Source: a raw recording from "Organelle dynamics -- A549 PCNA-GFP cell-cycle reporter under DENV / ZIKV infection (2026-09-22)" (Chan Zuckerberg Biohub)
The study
Live A549 human lung adenocarcinoma cells, endogenously tagged with PCNA-GFP (a reporter of S-phase DNA replication foci), were left uninfected or infected with Dengue or Zika virus at MOI 5, and imaged in 3D on the mantis label-free and light-sheet microscope. Seeding was 70,000 cells per well.

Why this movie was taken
It is one of 28 fields of the uninfected control well C2, for comparison with the Dengue (C3) and Zika (C4) wells; it was not chosen for what it shows and may be uneventful. Left panel: PCNA fluorescence (white), an archive projection that may not span the cells' whole depth, reduced in size and shown at gamma 0.55; the brightest parts can saturate. Right panel: label-free phase of the same field, one plane only. 0.227 µm per pixel; 91 frames, 30 min apart, from 3 to 48 h after the other wells were infected. This well received no virus. Contrast is fixed; bleaching, drift and focus are uncorrected. Machine-predicted nucleus and membrane channels are not shown. Fields of one well can overlap, so they are not independent replicates.

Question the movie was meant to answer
How do the PCNA signal, the cell cycle and the appearance of uninfected cells behave over these 45 h, as a baseline for the infected wells?

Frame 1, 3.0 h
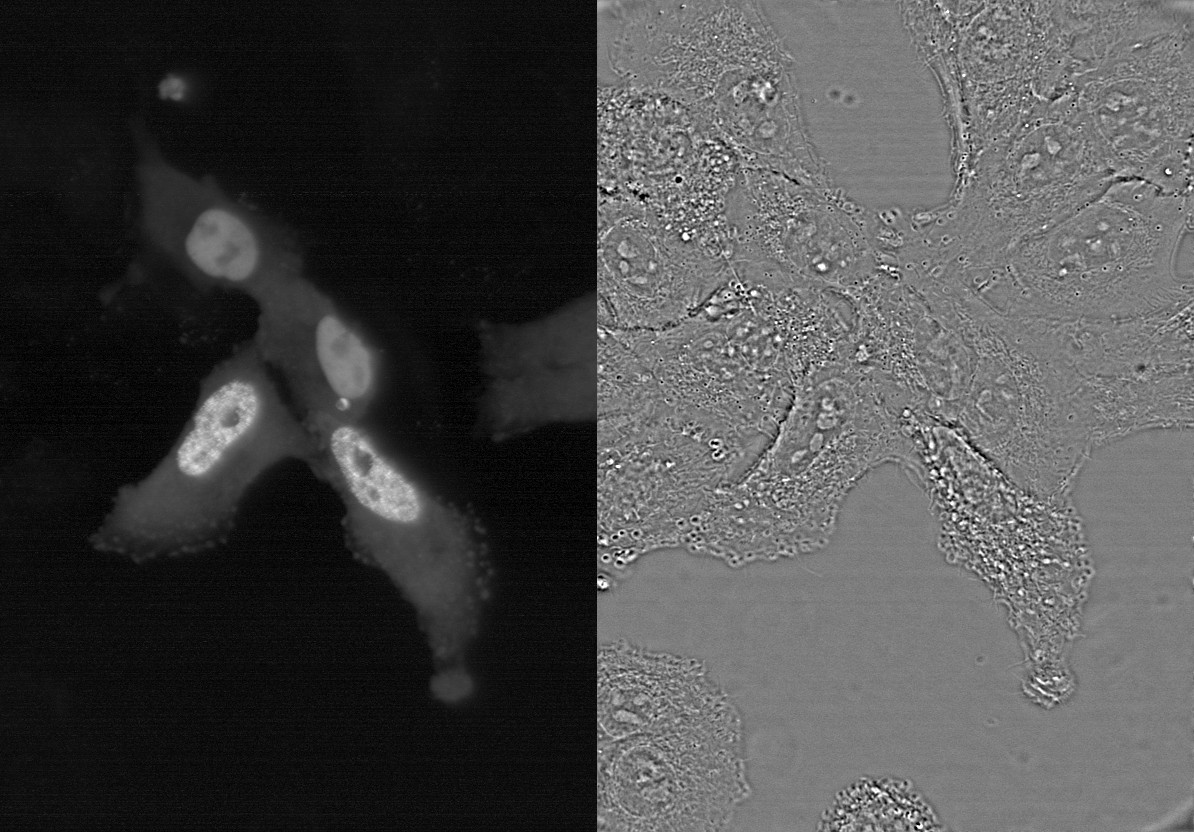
These A549 lung carcinoma cells are proliferating without virus, and PCNA-GFP reports where some of them are in the cell cycle. PCNA is the ring-shaped clamp that encircles DNA and tethers polymerases. In other PCNA reporter cells, it is diffuse through the nucleus in G1 and G2 and gathers into foci at replication sites during S phase. Foci are typically fine and numerous early, lie around nucleoli and the nuclear rim in mid S, and become few and large late. When the nuclear envelope breaks down at mitosis, the protein spreads through the cell. The movie asks how this cycle, and cell growth and health, run without infection.

Cells now form a loose epithelial patch beside bare substrate, with room to spread. Only four nuclei show clear PCNA signal although phase shows many more cells, so the reporter is probably expressed in only a fraction. The two lower labelled cells are replicating DNA: their nuclei are bright and densely granular around dark nucleoli, suggesting early to mid S. The two upper nuclei are dimmer and smooth, so they are outside S phase, but one frame cannot separate G1 from G2. The lower right replicating cell is elongated, ending in a rounded tip that may be a retracting tail.

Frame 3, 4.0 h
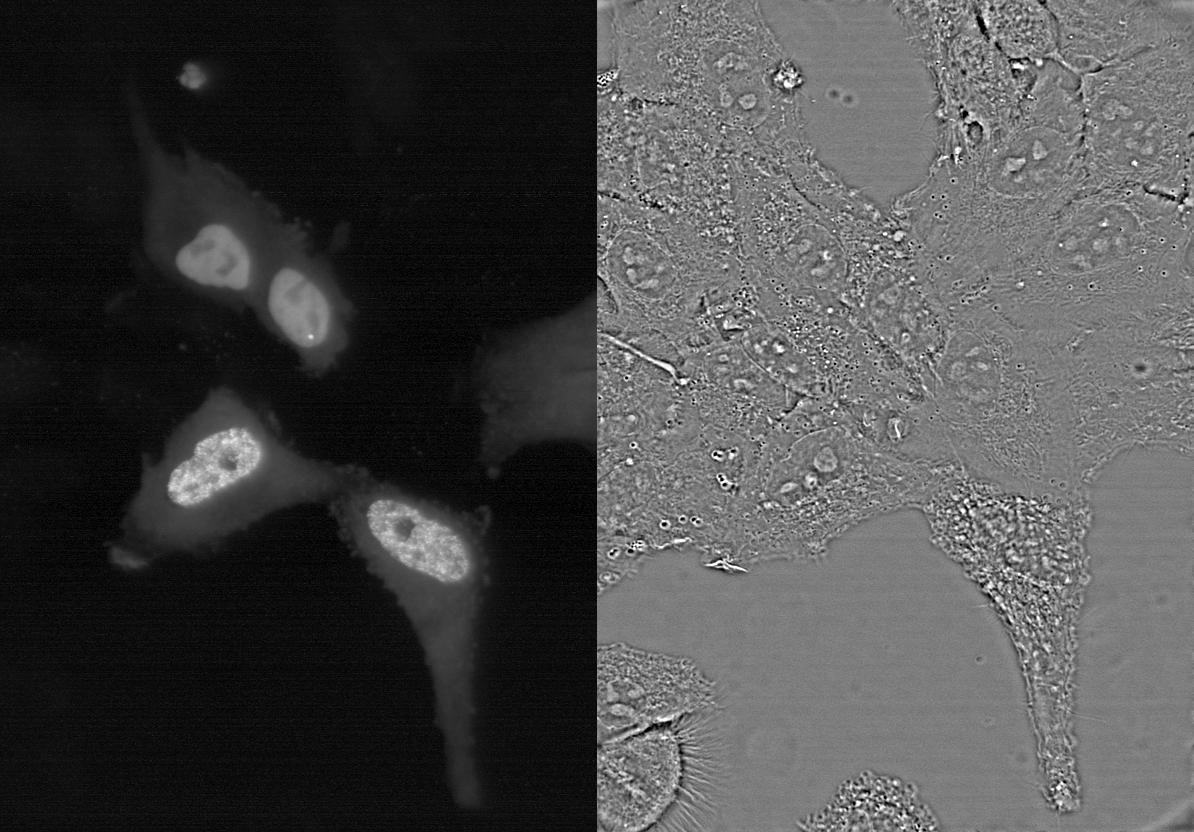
The two replicating cells stay in S phase while moving: PCNA remains in dense granules around dark nucleoli, with no clear shift to the large, sparse foci of late S. Little change in an hour fits a phase that in cultured human cells usually lasts many hours.

The lower right cell pushes its narrow tip into bare substrate, and its nucleus follows, which corrects my reading of that tip as a retracting tail. Actin-driven protrusion with adhesion probably powers this. The two upper nuclei remain smooth but draw together as their cytoplasm pulls away from the replicating pair. The bright dot first seen beside one nucleus now overlies its edge, so it is probably a cytoplasmic aggregate or micronucleus rather than a replication focus.

Unlabelled cells are already dividing. At the top edge, one rounds up at 3.5 h with rod-like dense chromatin and by 4.0 h is two granular bodies. At the lower left, another draws in its margin on radiating retraction fibres; its nuclear outline, clear at 3.0 h, has gone and dense rods lie across its middle, so it is probably in mitosis.

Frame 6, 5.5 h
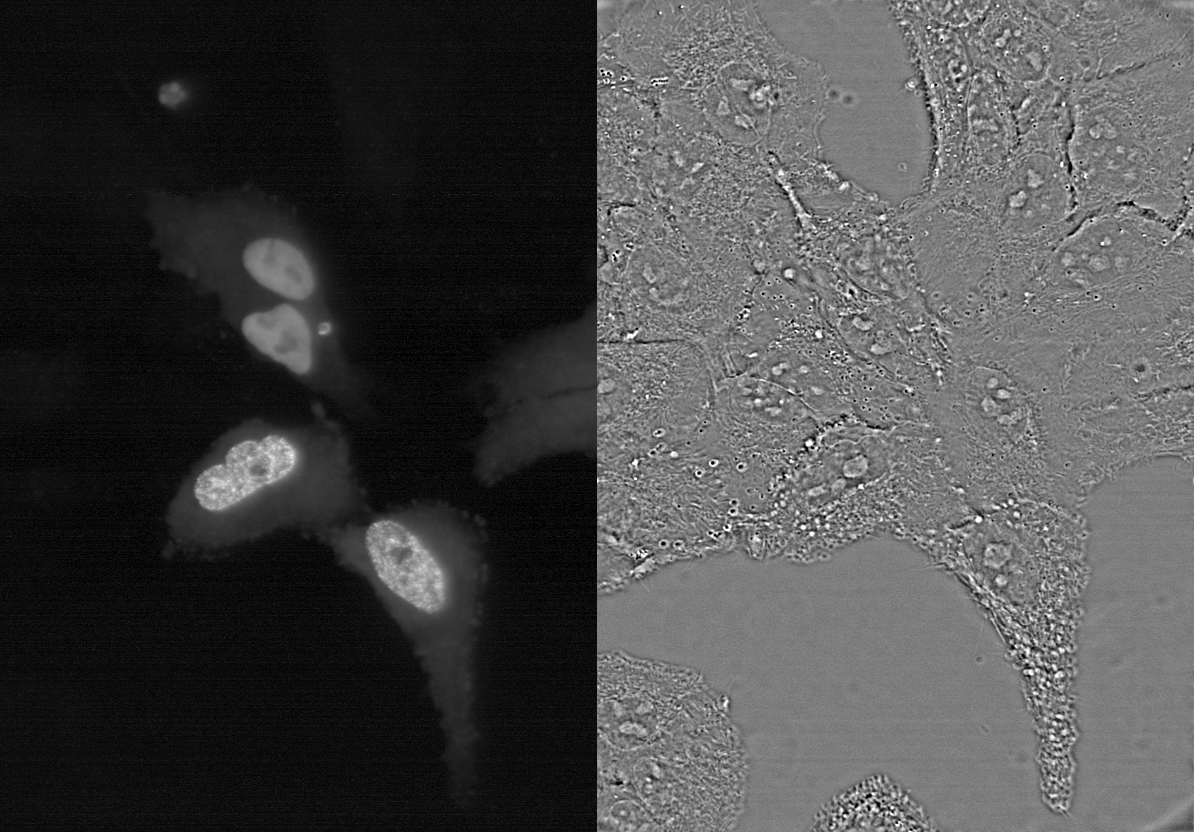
The two upper nuclei pivot around each other: they touch, then the oval one moves above the lobed one, without losing their smooth PCNA signal. They seem to lie in one continuous cytoplasm, so this is probably a binucleate cell whose nuclei are turned by microtubule motors, although two tightly apposed cells remain possible. The bright dot separates from the nucleus and resolves into a small ring in the cytoplasm. This rules out a replication focus and favours a vesicle or hollow aggregate, though a micronucleus is not excluded.

The lower pair remains in S phase with dense foci. The left nucleus becomes more deeply lobed as its cell moves and shifts shape, probably under cytoskeletal force. That cell extends a thin ruffle over bare substrate, then withdraws it within the hour. Its elongated neighbour's tip has stalled.

The lower-left unlabelled cell completes its division: at 4.5 h a boundary separates two bodies where one had rounded, and by 5.5 h two nuclei with nucleoli lie there. The top-edge pair likewise re-forms two nucleolated nuclei by 5.0 h.

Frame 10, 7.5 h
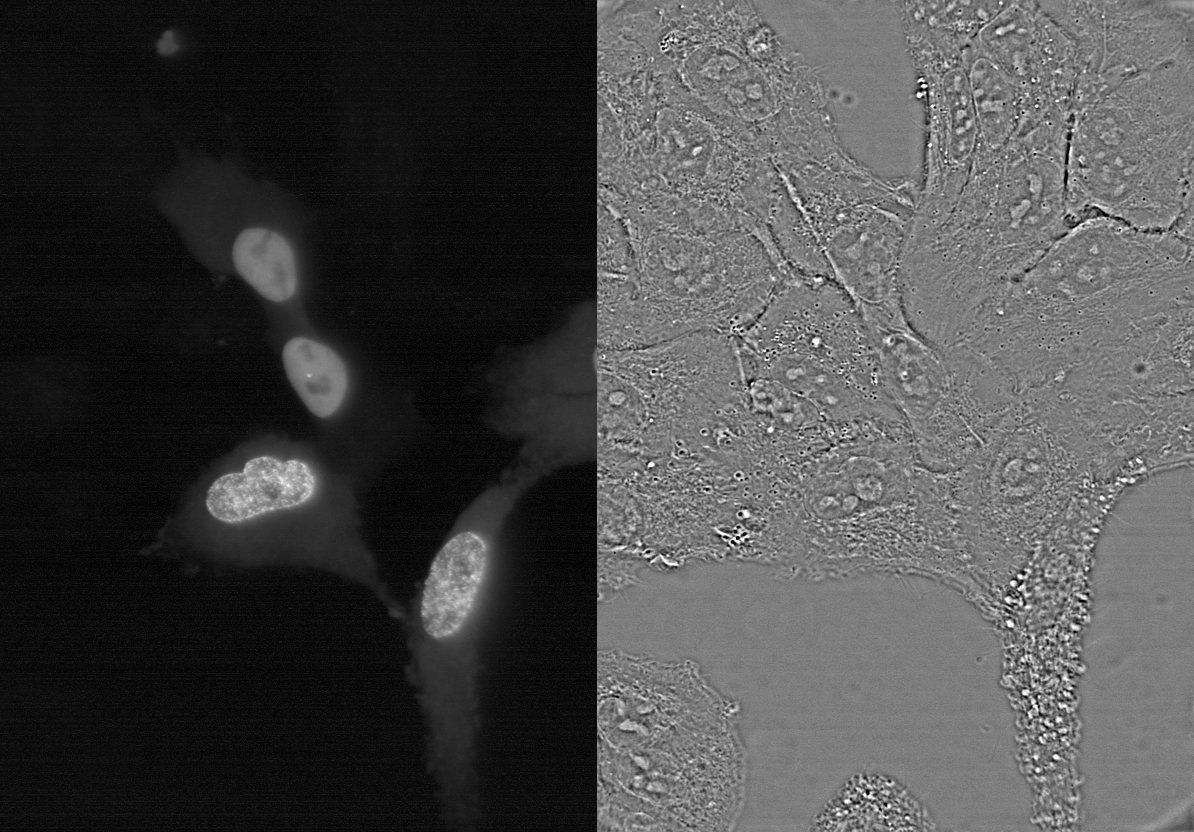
The two upper nuclei draw apart, and the cytoplasm between them narrows to a neck, brighter around the upper nucleus than the lower. This weakens my binucleate reading and favours two separating cells, perhaps sisters in G1, although a stretched binucleate cell is still possible. Both nuclei keep smooth PCNA, so neither has entered S phase. A bright spot flares beside the lower nucleus at 6 h, and smaller spots then appear at its edge or over it. Such changing positions suit cytoplasmic aggregates or vesicles better than replication foci.

The lower pair is still replicating. The left nucleus now has a brighter rim of foci, which hints at mid S phase, but no large late-S foci appear. The elongated cell swings its nucleus round, joins a labelled neighbour through a rear process that thickens after 7 h, and becomes spindle-shaped. Its tip pulls back at 7 h, then extends again. Its contact with the left cell is drawn into a thin tether, probably by actomyosin tension as the cells pull apart.

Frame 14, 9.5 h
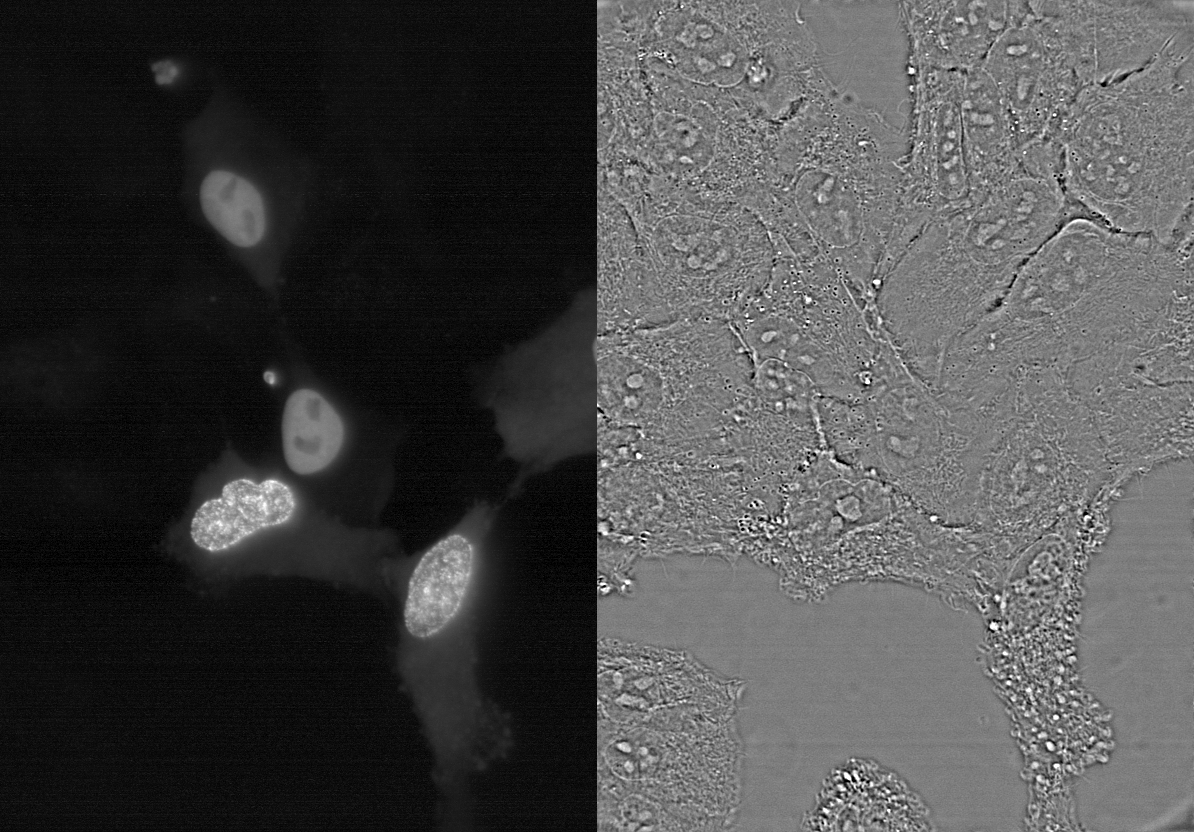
The two upper cells complete their separation: the neck between them thins from 8.5 h and by 9.5 h only a faint trace remains. This favours two cells pulling apart, probably by migrating in opposite directions, though fission of a binucleate cell would look similar. Their smooth PCNA persists, so neither has started replicating. The bright spot over the lower nucleus at 8 h lies outside it as a small ring from 8.5 h and is farther away by 9.5 h, again favouring a cytoplasmic body.

Both lower nuclei remain in S phase. The elongated cell's nucleus now also shows a sharper rim and brighter interior foci, suggesting that both are passing through mid S as replication moves to peripheral and perinucleolar chromatin; large, sparse late-S foci are still absent.

The tether between these cells breaks by 8 h and both ends recoil, suggesting it was under tension. The left cell then extends a broad process and regains apparent contact by 9.5 h, while the elongated cell's rear link thins to a thread and its front puts out a side ruffle.

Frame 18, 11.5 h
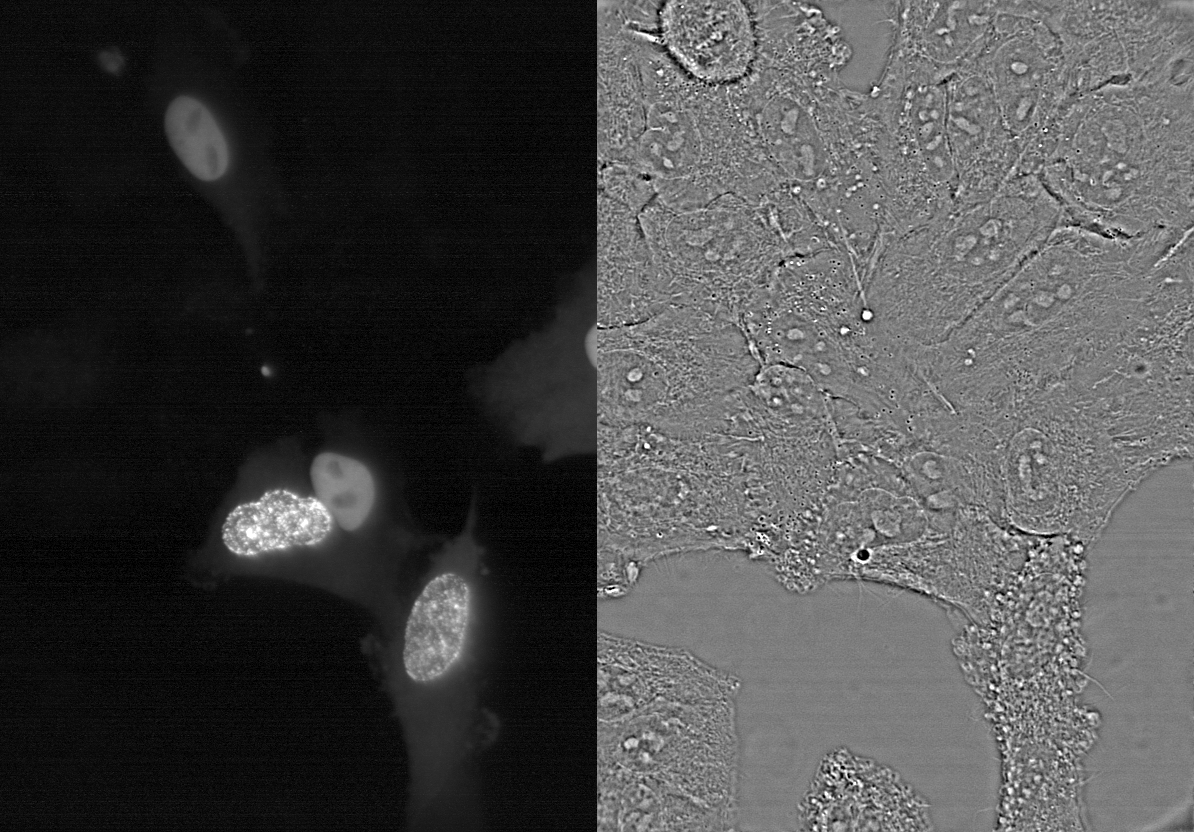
The left replicating cell is probably moving from mid toward late S phase: PCNA in its lobed nucleus gathers into brighter, coarser clusters by 11.0-11.5 h, although many fine foci and a bright rim remain. The elongated cell's nucleus keeps its rim and interior foci, so it looks less advanced.

The two separated cells keep moving apart with smooth PCNA. The upper one trails a tapering tail, while the lower one's nucleus comes to rest against the lobed nucleus. The small PCNA-bright body stays almost in place and shrinks, ending beyond that cell's visible cytoplasm. It was probably shed or left on a retraction fibre, which weakens the micronucleus option.

The elongated cell loses its rear link by 10 h, then tapers to a spike.

At the top edge, an unlabelled cell rounds up between 11.0 and 11.5 h, leaving fibres at its margin. Such rapid rounding suggests mitotic entry, but detachment or death is possible because condensed chromosomes are not resolved.

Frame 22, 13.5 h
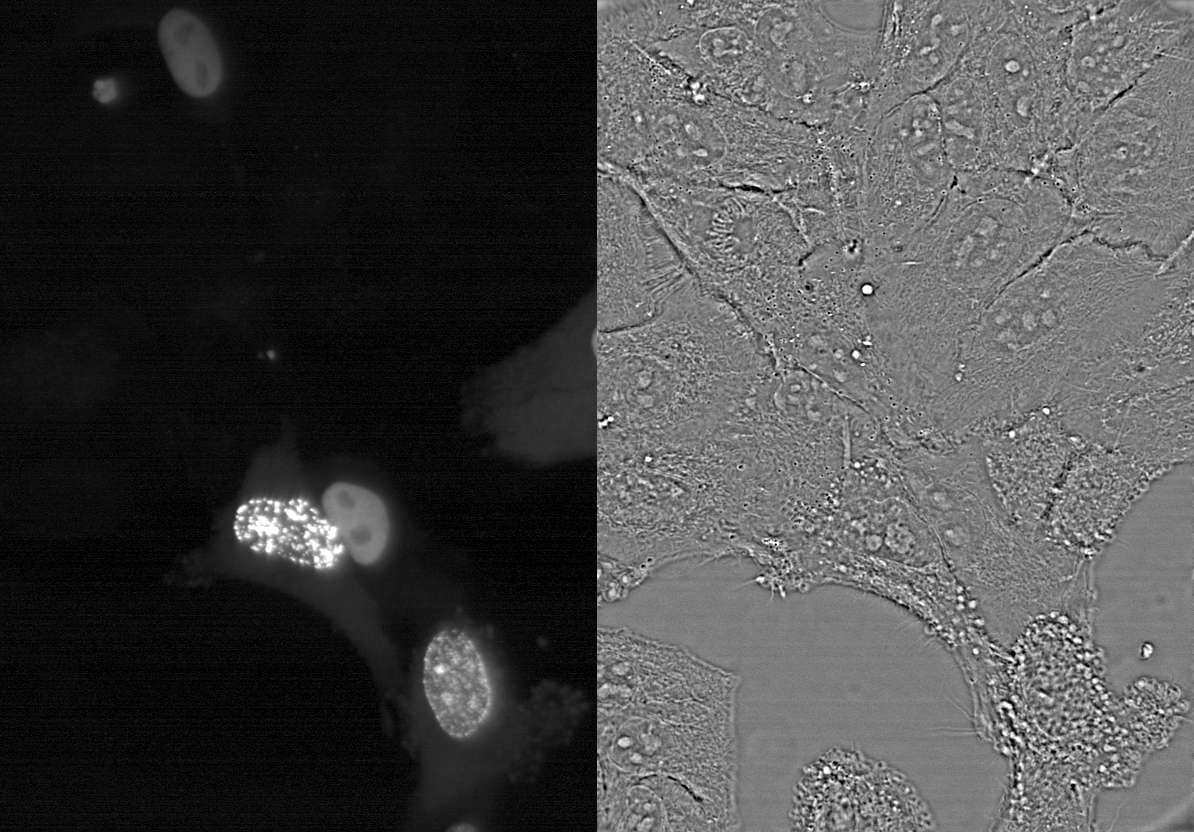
The lobed nucleus has moved into late S phase: its PCNA foci coarsen from 12.5 h, and by 13.5 h they are large, very bright clusters with dark gaps between them. This pattern fits the late copying of heterochromatin. The elongated cell's nucleus keeps its rim and mixed interior foci, so it is still probably in mid S. The two smooth nuclei have not started replicating.

An unlabelled cell to the right of the smooth lower nucleus divides. It is flat at 12.5 h, a sphere at 13.0 h, and by 13.5 h two granular cells lie side by side, re-spreading. The top-edge cell that rounded at 11.5 h is flat again by 12.0 h, and two nuclei with nucleoli lie near that site by 13.5 h, so mitosis is now likelier than death. A third cell rounds at the upper right at 12.0 h and flattens by 13.0 h, probably another division.

The elongated cell briefly extends a process toward its labelled right neighbour at 13.0 h, then puts out a broad ruffle over bare substrate.

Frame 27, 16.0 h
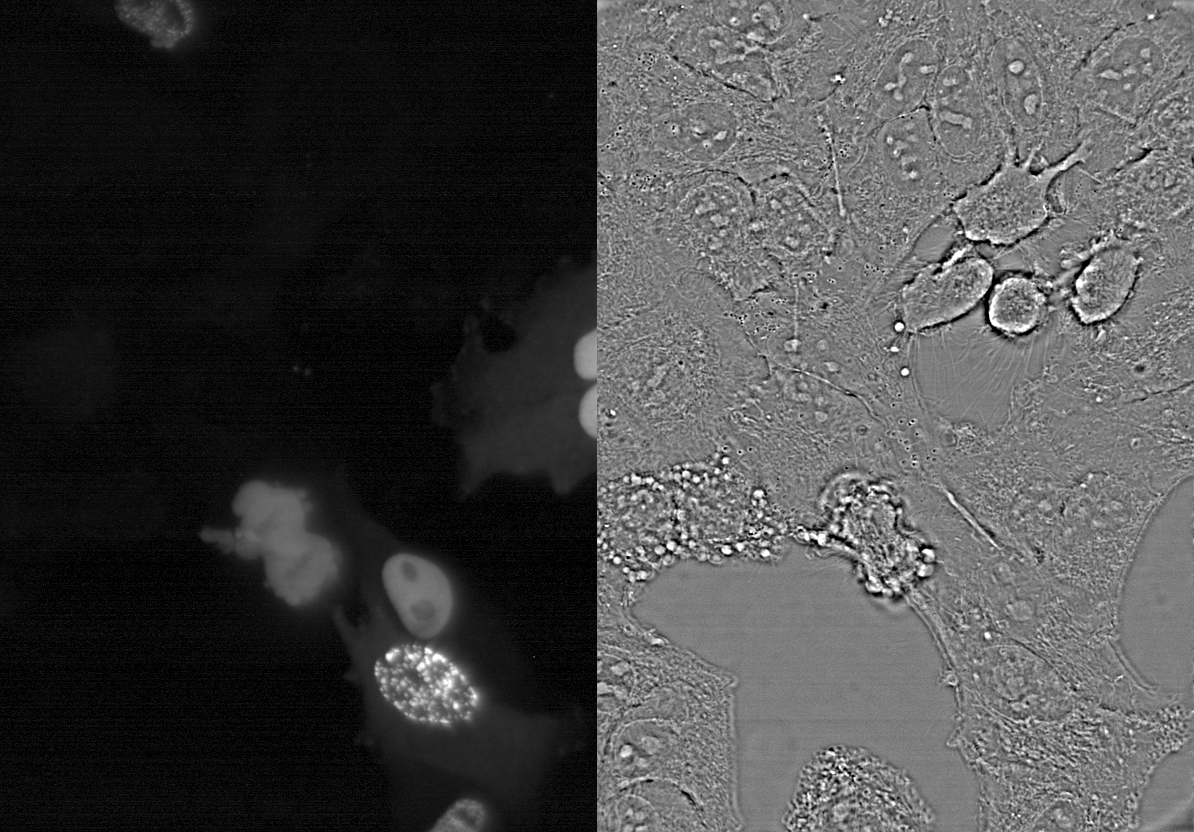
The lobed-nucleus cell finishes replication and enters division, giving this baseline its first PCNA-followed passage from S phase to mitosis. PCNA shrinks to a few large foci on a diffuse background at 14.0 h and is almost smooth by 14.5 h, as clamps come off copied DNA. G2 appears brief, about an hour: by 15.5 h the cell is round and PCNA fills it, so the nuclear envelope has broken down. At 16.0 h a waist and blebbing poles indicate cytokinesis. Its S phase therefore lasted at least about 11 h.

The elongated cell's foci coarsen by 16.0 h, suggesting late S. The upper smooth nucleus gains rim and interior foci from 15.5 h, as it leaves through the top edge, so it has begun replicating, while its possible sister stays smooth. A separate labelled nucleus, already granular and so in S phase, enters at the bottom edge from about 14.0 h, and two smooth nuclei show at the right edge.

Unlabelled neighbours also divide: two round up in turn and become pairs by 14.5 and 15.0 h, then re-spread. At the upper right another rounds by 15.0 h and splits by 15.5 h, and two more rounded cells at 15.5 h become four bodies by 16.0 h, probably two daughter pairs, with retraction fibres bordering the space they vacated.

